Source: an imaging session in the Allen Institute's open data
# One flash, three beats: inhibitory cells in the visual cortex of an impatient mouse

A picture flashes on for a quarter of a second. When this mouse was running, the inhibitory neurons of its visual cortex answered with one broad swell of activity. When it stood still, the same population answered three times, and the third answer came while the screen was blank. Between half and four fifths of the cells joined this rhythm, the deep ones slightly ahead of the shallow ones.

The mouse made different mistakes in the two states. Standing, it often licked for pictures that had not changed. In a few spells of running it nearly stopped licking and let real changes pass, although its inhibitory cells signalled them at full strength and its legs braked for them.

## The circuit and the experiment

Inhibitory neurons release GABA and control when and how strongly their neighbours fire. Other work has established several families. Parvalbumin (PV) cells follow local excitation quickly and inhibit cell bodies. Somatostatin (SST) cells inhibit dendrites. VIP cells mainly inhibit other inhibitory cells. Neurogliaform cells, common in the outermost layer, spread a slow, diffuse inhibition. Here all families carried the same fast calcium indicator, jGCaMP8s, so any family name given to a cell below is a guess.

The recording followed 517 cell bodies in the primary visual cortex of one four-month-old male. They lay in a column 400 µm wide, at eight depths from 40 to 305 µm, which spans roughly layers 1 to 3. I call 40–80 µm shallow and 240–305 µm deep. Each cell was sampled about 9.5 times a second, and averages over many flashes resolve finer timing. Activity is given as percent fluorescence above baseline (ΔF/F), and differences as percentage points. These numbers are not firing rates.

For an hour, one of eight natural pictures appeared for 250 ms every 750 ms. The picture repeated until it changed, and a prompt lick after a change earned water. A premature lick restarted the trial. Five minutes of grey screen came before and after the task, and ten repeats of a 30-second film ended the session. The mouse was free to run on a disc, and did so for 37% of the task.

This was a late training session labelled "lapsed", which normally means that an animal has learned the task and then slipped below the performance criterion. The mouse caught 87 of 118 changes, with a median delay of 0.40 s. It also licked too early on 86% of its 979 trials, typically starting a new bout of licks every 3.4 s.

## In stillness the flashes set the inhibitory network beating at 4 Hz

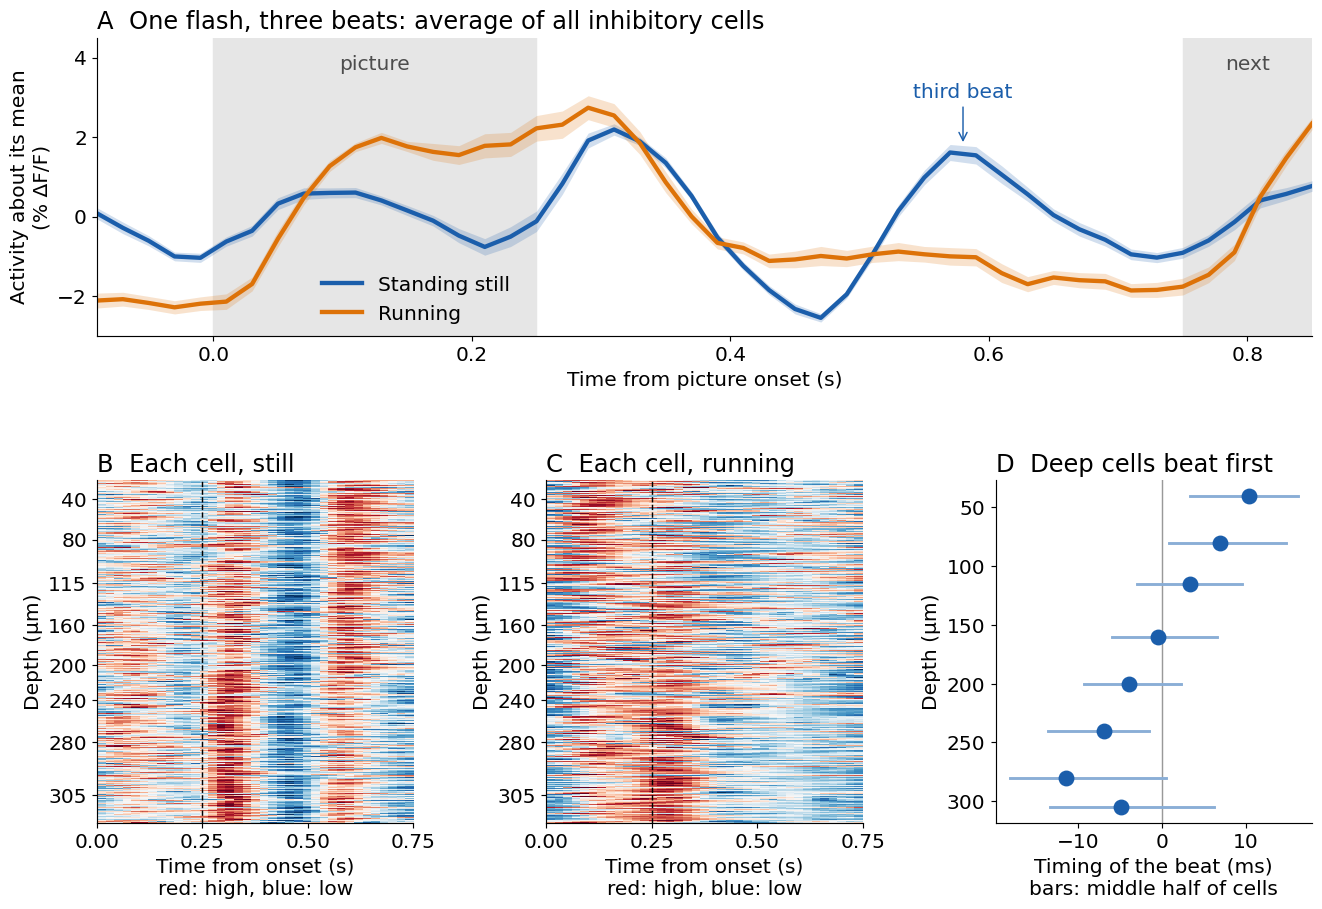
When the mouse was neither moving nor licking, the population peaked about 90, 310 and 570 ms after each repeated picture appeared (panel A). Three peaks per flash make a rhythm of 4 Hz. The first two could be ordinary responses to the picture's arrival and departure. The third came 320 ms after the picture had gone. It rose 3.5 points from the preceding trough (95% interval 3.1 to 4.0). During running, the same measure was 0.0 (−0.3 to 0.4).

The third beat followed all eight pictures and held through every quarter of the hour. Of the 517 cells, 70% showed this beat and 82% carried a reliable 4 Hz component, with virtually none in opposition to the rest. The rhythm reached deep cells about 17 ms before shallow ones, with intermediate depths in between (panel D). That delay was similar in both halves of the session.

Movement of the brain should brighten some cells and dim others, so it fits this uniform sign poorly. Stray screen light would not depend on running or return during the blank. The mesh of inhibitory fibres around the cells, the neuropil, also beat strongly and may inflate the count. With its signal subtracted in full, 50% of cells still beat in step and 1% against.

Mouse visual cortex is known to produce stimulus-evoked oscillations of 3–5 Hz that reduce its responsiveness (Einstein and colleagues, 2017). They have been tied to the loop between thalamus and cortex (Nestvogel and McCormick, 2022), though their origin is disputed, and familiar stimuli evoke a similar rhythm (Gao, Lim and Chubykin, 2021). My reading is that each flash sets this loop ringing, and that the arousal of running damps it. Excitation rising from the thalamic input layer would explain why deep cells lead, although slower calcium signals in shallow cells could also do so.

The session does not show a free-running oscillator. The grey screen produced no clear 4 Hz peak, and the task's own timing, 250 ms on and 500 ms off, is well suited to drive one. The third beat could be a single rebound from the pause that precedes it.

## Running recruits most cells, and a film overrules the exceptions

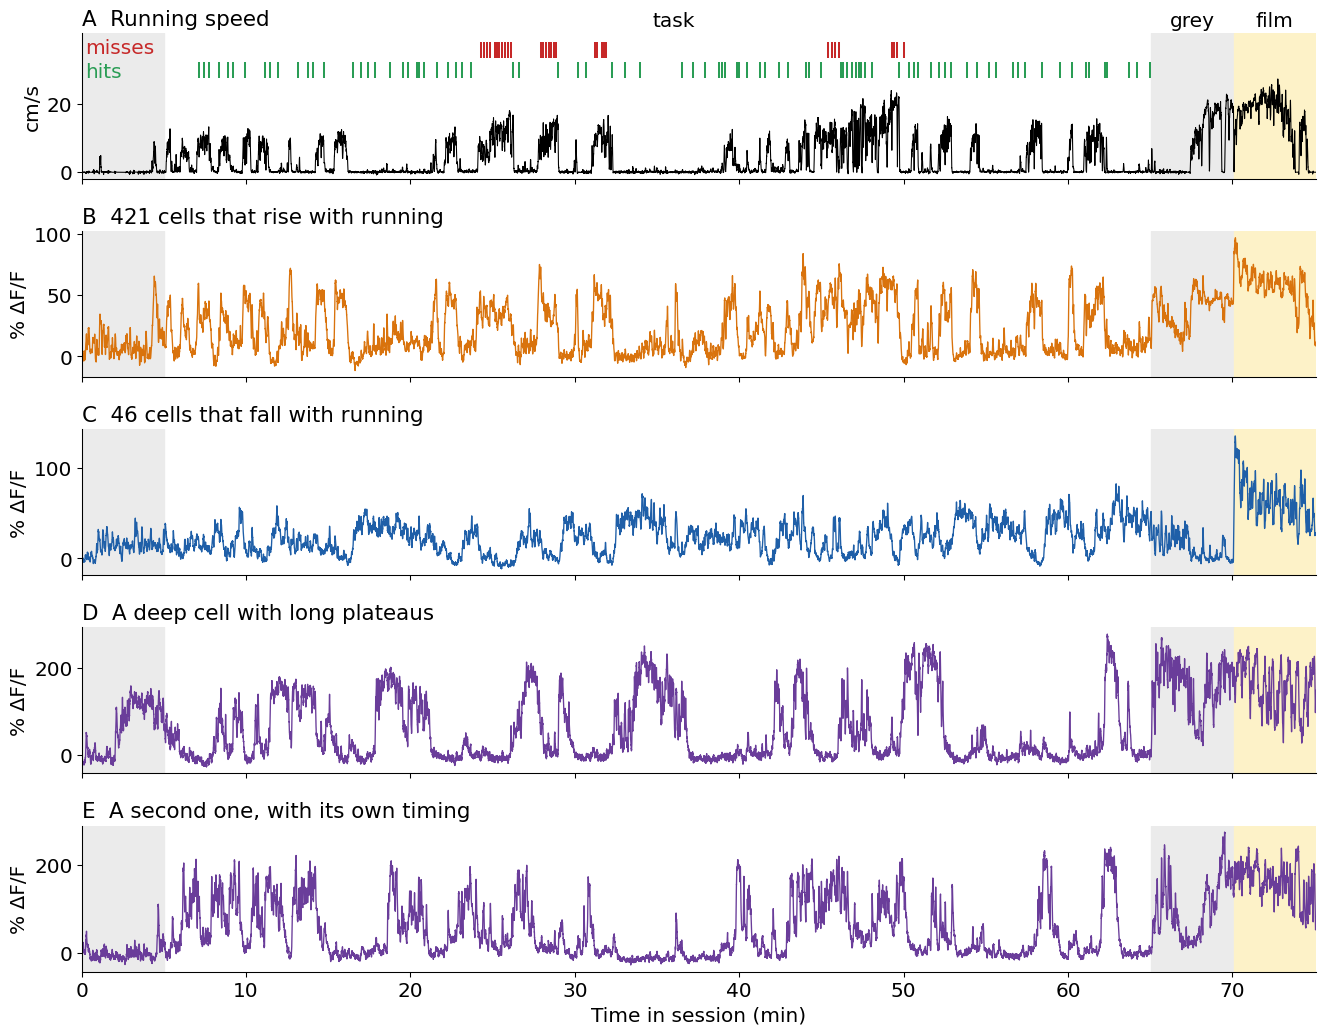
Running moved these cells far more than any flash did. Mean activity rose from 9% in stillness to 39% during running, whereas a repeated picture added only about 3 points in the running mouse. Running raised activity in 421 cells (81%) and lowered it in 46 (9%). Cells largely kept their rank order when the mouse later ran in front of a grey screen (correlation 0.74).

In either state, the population's pattern on a single held-out flash named the picture correctly about 99% of the time, against about 15% by guessing. That pattern lingered through the blanks between repeats. The fresh rise added by one flash was more informative during running, naming the picture 66% of the time against 32% in stillness.

The 46 cells that fell with running were commoner near the surface, making up 16% of shallow cells and 6% of deep ones. They averaged 30% in stillness, 11% during running in the task, and 2% during running on the grey screen. Then the film began, with the mouse still running at about the same speed, and they jumped to an average of 69% (panel C). In some 40 seconds of standing late in the film they averaged only 38%. Forty-two of the 46 were more active while running through the film than while standing through the task. This also argues that running had not simply pushed them out of focus.

So "suppressed by running" described these cells only under some visual conditions. Other work shows that the effect of locomotion on interneurons depends on visual context (Pakan and colleagues, 2016) and on molecular subtype (Bugeon and colleagues, 2022). A plausible mechanism is that cells recruited by running inhibit this minority, and that a moving scene supplies enough excitation to overcome them.

Sustained running was not needed for the high-activity state. When the flashes stopped at the end of the hour, mean activity climbed within seconds from 13% to 41% and averaged that for half a minute. The mouse took a step or two and licked 70 times, but stayed put. No still half-minute of the task had exceeded 27%, though one shorter surge, at 36 minutes, reached about 50% while the mouse stood and licked. These two events hint that arousal supplies part of what looks like a running signal, but the licking and the loss of the pictures could also have contributed.

## The cells register the changes that the mouse misses

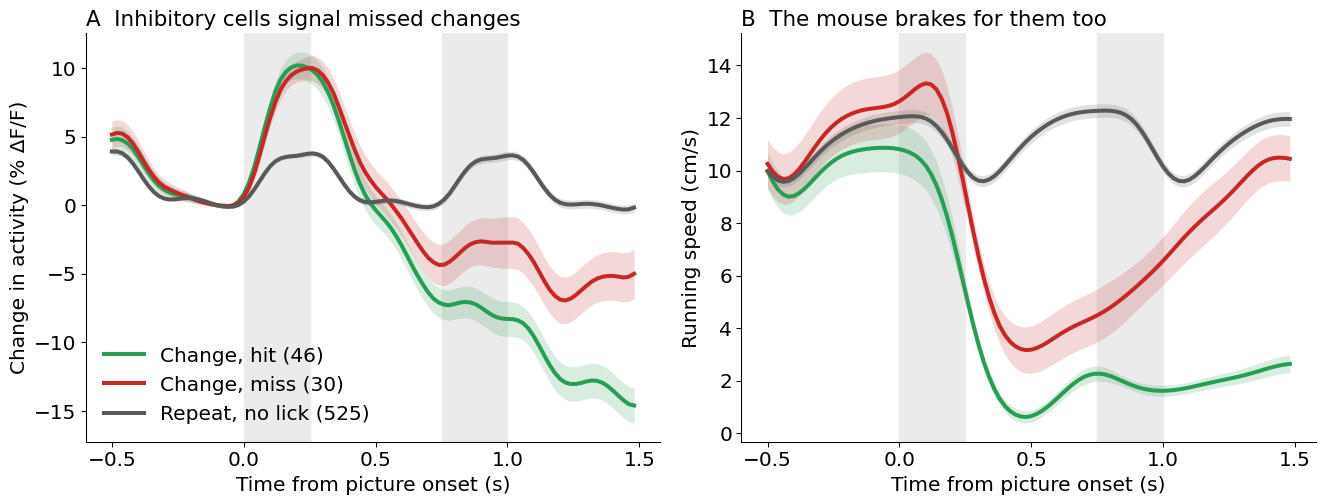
Standing or barely moving, the mouse caught 41 of 42 changes. It was also trigger-happy: once three seconds had passed without a lick, it licked at 57% of unchanged pictures. Running, it caught only 46 of 76 changes and licked at 17% of such unchanged pictures. Thirty of its 31 misses therefore came on the move.

Running alone does not explain them. The mouse ran about as fast before hits as before misses (11 and 12 cm/s). Nearly all the misses fell in five stretches, about five minutes in total, when it licked at only 5% of those unchanged pictures. In the rest of its running it licked at 27% of them and caught essentially every change. Because changes came only when the mouse held off licking, these few minutes contained a quarter of them.

A change raised population activity by 7.7 points, three times the 2.5 points evoked by the same pictures as repeats in the same state. Changes drove 62% of cells more strongly than repeats did, and only 1% less strongly. The likely cause is release from adaptation, since a new picture recruits inputs that the preceding flashes have not tired.

Misses did not weaken this signal. During running it measured 8.2 ± 0.8 points on hits and 8.1 ± 0.7 on misses (mean and standard error). The population pattern separated held-out changes from repeats with a score of 0.91 on hits and 0.92 on misses, where 0.5 is chance and 1 is perfect.

The mouse's legs showed that news of the change also reached its motor system. On 19 of the 25 misses that began at a brisk pace, it cut its speed by more than half within 0.6 s. It did so on only 11% of repeats without a lick. On 11 of all 31 misses it then licked too late. Yet it also braked on 11 of the 14 brisk misses that drew no lick for three seconds.

Most of these misses were therefore unlikely to be failures of seeing. The probable bottleneck lies beyond this circuit, in passing spells when the mouse was slow or unwilling to turn a detected change into a lick. Whether the braking was a learned response or a startle cannot be told.

## Inhibitory cells stir before an impulsive lick

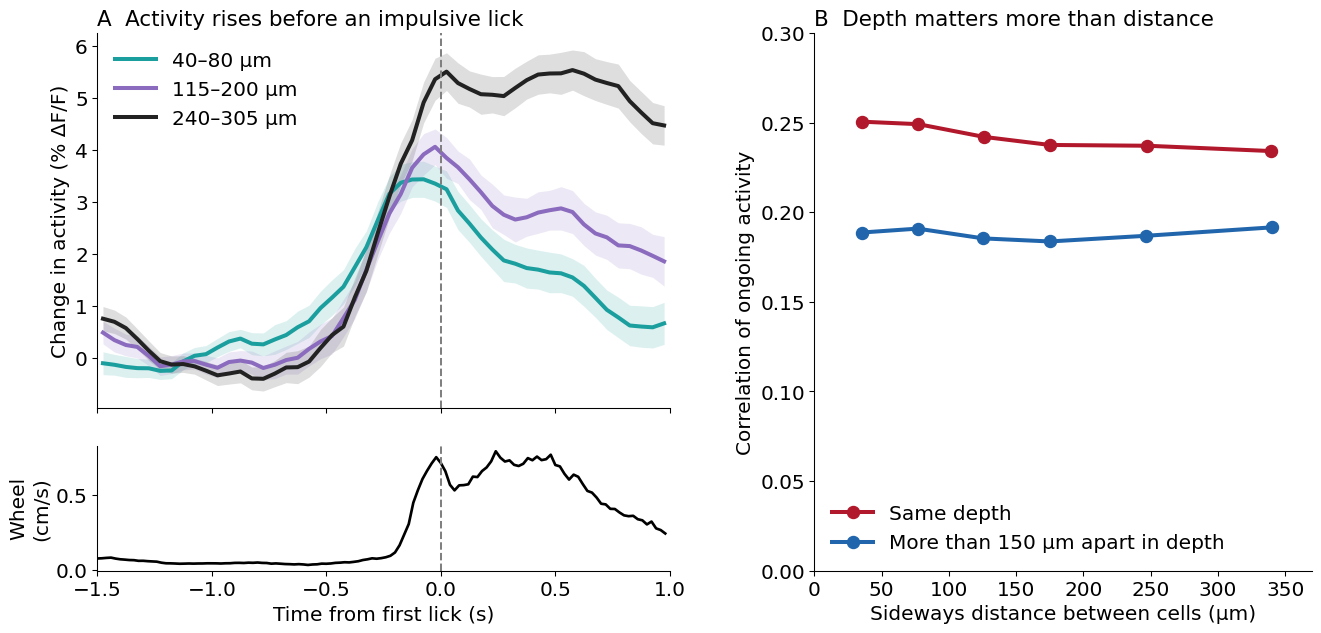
The mouse's impatience supplied 433 lick bouts that began from stillness, after at least two quiet seconds, with no change on the screen. Inhibitory activity rose ahead of them (panel A). Beyond the usual flash response, it was up by 1.5 points between 450 and 250 ms before the tongue touched the spout, and by 4.3 points just before contact. At matched moments without a lick it fell by up to 1 point. Sixty-five percent of cells took part in the rise (48% with the neuropil subtracted in full), and about one in ten did the opposite.

The disc typically twitched about 200 ms before the lick. The cells rose earlier than this, even in the 243 bouts in which the disc stayed motionless until then. After the lick the depths parted. Between half a second and a second later, deep cells were still 5.1 points up, while shallow cells had fallen back to 1.0. Shallow cells also appear to start first, but a similar gap between depths developed during waits without a lick.

It is tempting to say that the cortex mistook a repeat for a change. In the standing mouse, repeats that drew a lick did evoke more activity than those that did not (2.7 against 0.6 points). But the pattern across cells barely resembled that of a change, scoring 0.58 where real changes scored 0.90. In the running mouse, repeats that drew a lick evoked no extra activity at all (2.5 against 3.2 points). Nor did the cells give much advance warning. Among equally long waits, their activity just before a flash predicted a lick to it with a score of only 0.60.

The rise more likely reflects a brief surge of arousal or motor preparation, delivered by neuromodulators or by feedback from other cortical areas. Such a surge would have little to add in a mouse that is already running. Small face or eye movements, which I could not measure, might also precede the lick and drive the cells.

## Depth sorts the cells more than sideways distance does

Deep and shallow cells favoured different parts of the flash cycle. During running, shallow cells peaked about 110 ms after a picture appeared and deep cells at about 300 ms. Pictures reliably excited 77% of deep cells and about 55% of those at middle and shallow depths. With the neuropil subtracted in full, the shares were 56%, 37% and 28% from deep to shallow. Activity that climbed through the blank towards the next picture showed the reverse gradient, appearing in 18%, 27% and 43%.

VIP cells are known to ramp up between familiar pictures in this task (Garrett and colleagues, 2020). A shift from VIP and layer 1 cells near the surface to PV and SST cells below would produce this gradient. The climb need not mean expectation, however. The running mouse slowed slightly at every flash and sped up in every blank, and the cells may have followed that.

Sideways position mattered little (panel B of the last figure). With the average effects of pictures, running and licking set aside, neighbours 15–50 µm apart at one depth had a correlation of 0.25. Cells more than 300 µm apart at that depth had only slightly less, 0.23. Cells separated by more than 150 µm in depth had 0.19, even when one lay almost directly above the other. A cell thus resembled a distant partner in its own layer more than one far beneath it. Most of that advantage came from the shallow cells, which were the most tightly coupled (0.29). Subtracting the neuropil in full lowered all these values and kept their order.

Picture preferences were at most weakly clustered. Judged by overall activity during each picture, their similarity was 0.18 for near and far pairs alike. Judged by the rise at each flash during running, neighbours were somewhat more alike than distant cells (0.35 against 0.25). In stillness 43% of all cells were most active during the same one of the eight pictures, and during running 26%. This fits a network in which each inhibitory cell pools many excitatory inputs, while signals about the animal's state spread widely within a layer.

## Two cells keep their own time

Most cells moved with the crowd. For the typical cell, activity at the other depths predicted 72% of its slow fluctuations. Two cells at 280 µm stood out, with large signals of which only 8% and 16% were predictable (panels D and E of the session figure).

Each switched between a quiet state near 7% and plateaus averaging 132% in one cell and 109% in the other. Plateaus often lasted over a minute, reached 199 and 225 s during the task, and filled 35% and 40% of the hour. The two cells were only weakly related to each other (correlation 0.22). One leaned towards stillness, and the other tended to rise about half a minute after running. The surrounding neuropil changed by only about 1% between their quiet and active states, which argues against a shift in focus.

Some interneurons, especially neurogliaform cells, can accumulate excitation and then fire on their own long after it ends. This "barrage firing" has been induced artificially in slices and in anaesthetised mice (Suzuki, Tang and Bekkers, 2014). These two cells might be doing something similar unprompted. That is a guess from two hand-picked examples, and slow neuromodulation or unhealthy calcium handling could look the same.

## What one session can say

In this mouse, the upper-layer inhibitory network combined a dependable report of picture changes with a background that depended heavily on the animal's state. Stillness brought low activity, a shared 4 Hz beat and most of the impulsive licking. Running brought high activity, a single response per flash and, in a few spells, nearly all the misses. The change signal survived both states, so this animal's errors seem to arise mainly in deciding whether and when to act.

These are associations within one session. Excitatory cells, the thalamus and the pupil were not measured. The focal planes drifted by up to about 10 µm and the deeper ones brightened, so comparisons between distant parts of the session are the least secure. Whether the beat grew with training, or would survive a different flash interval, remains open.

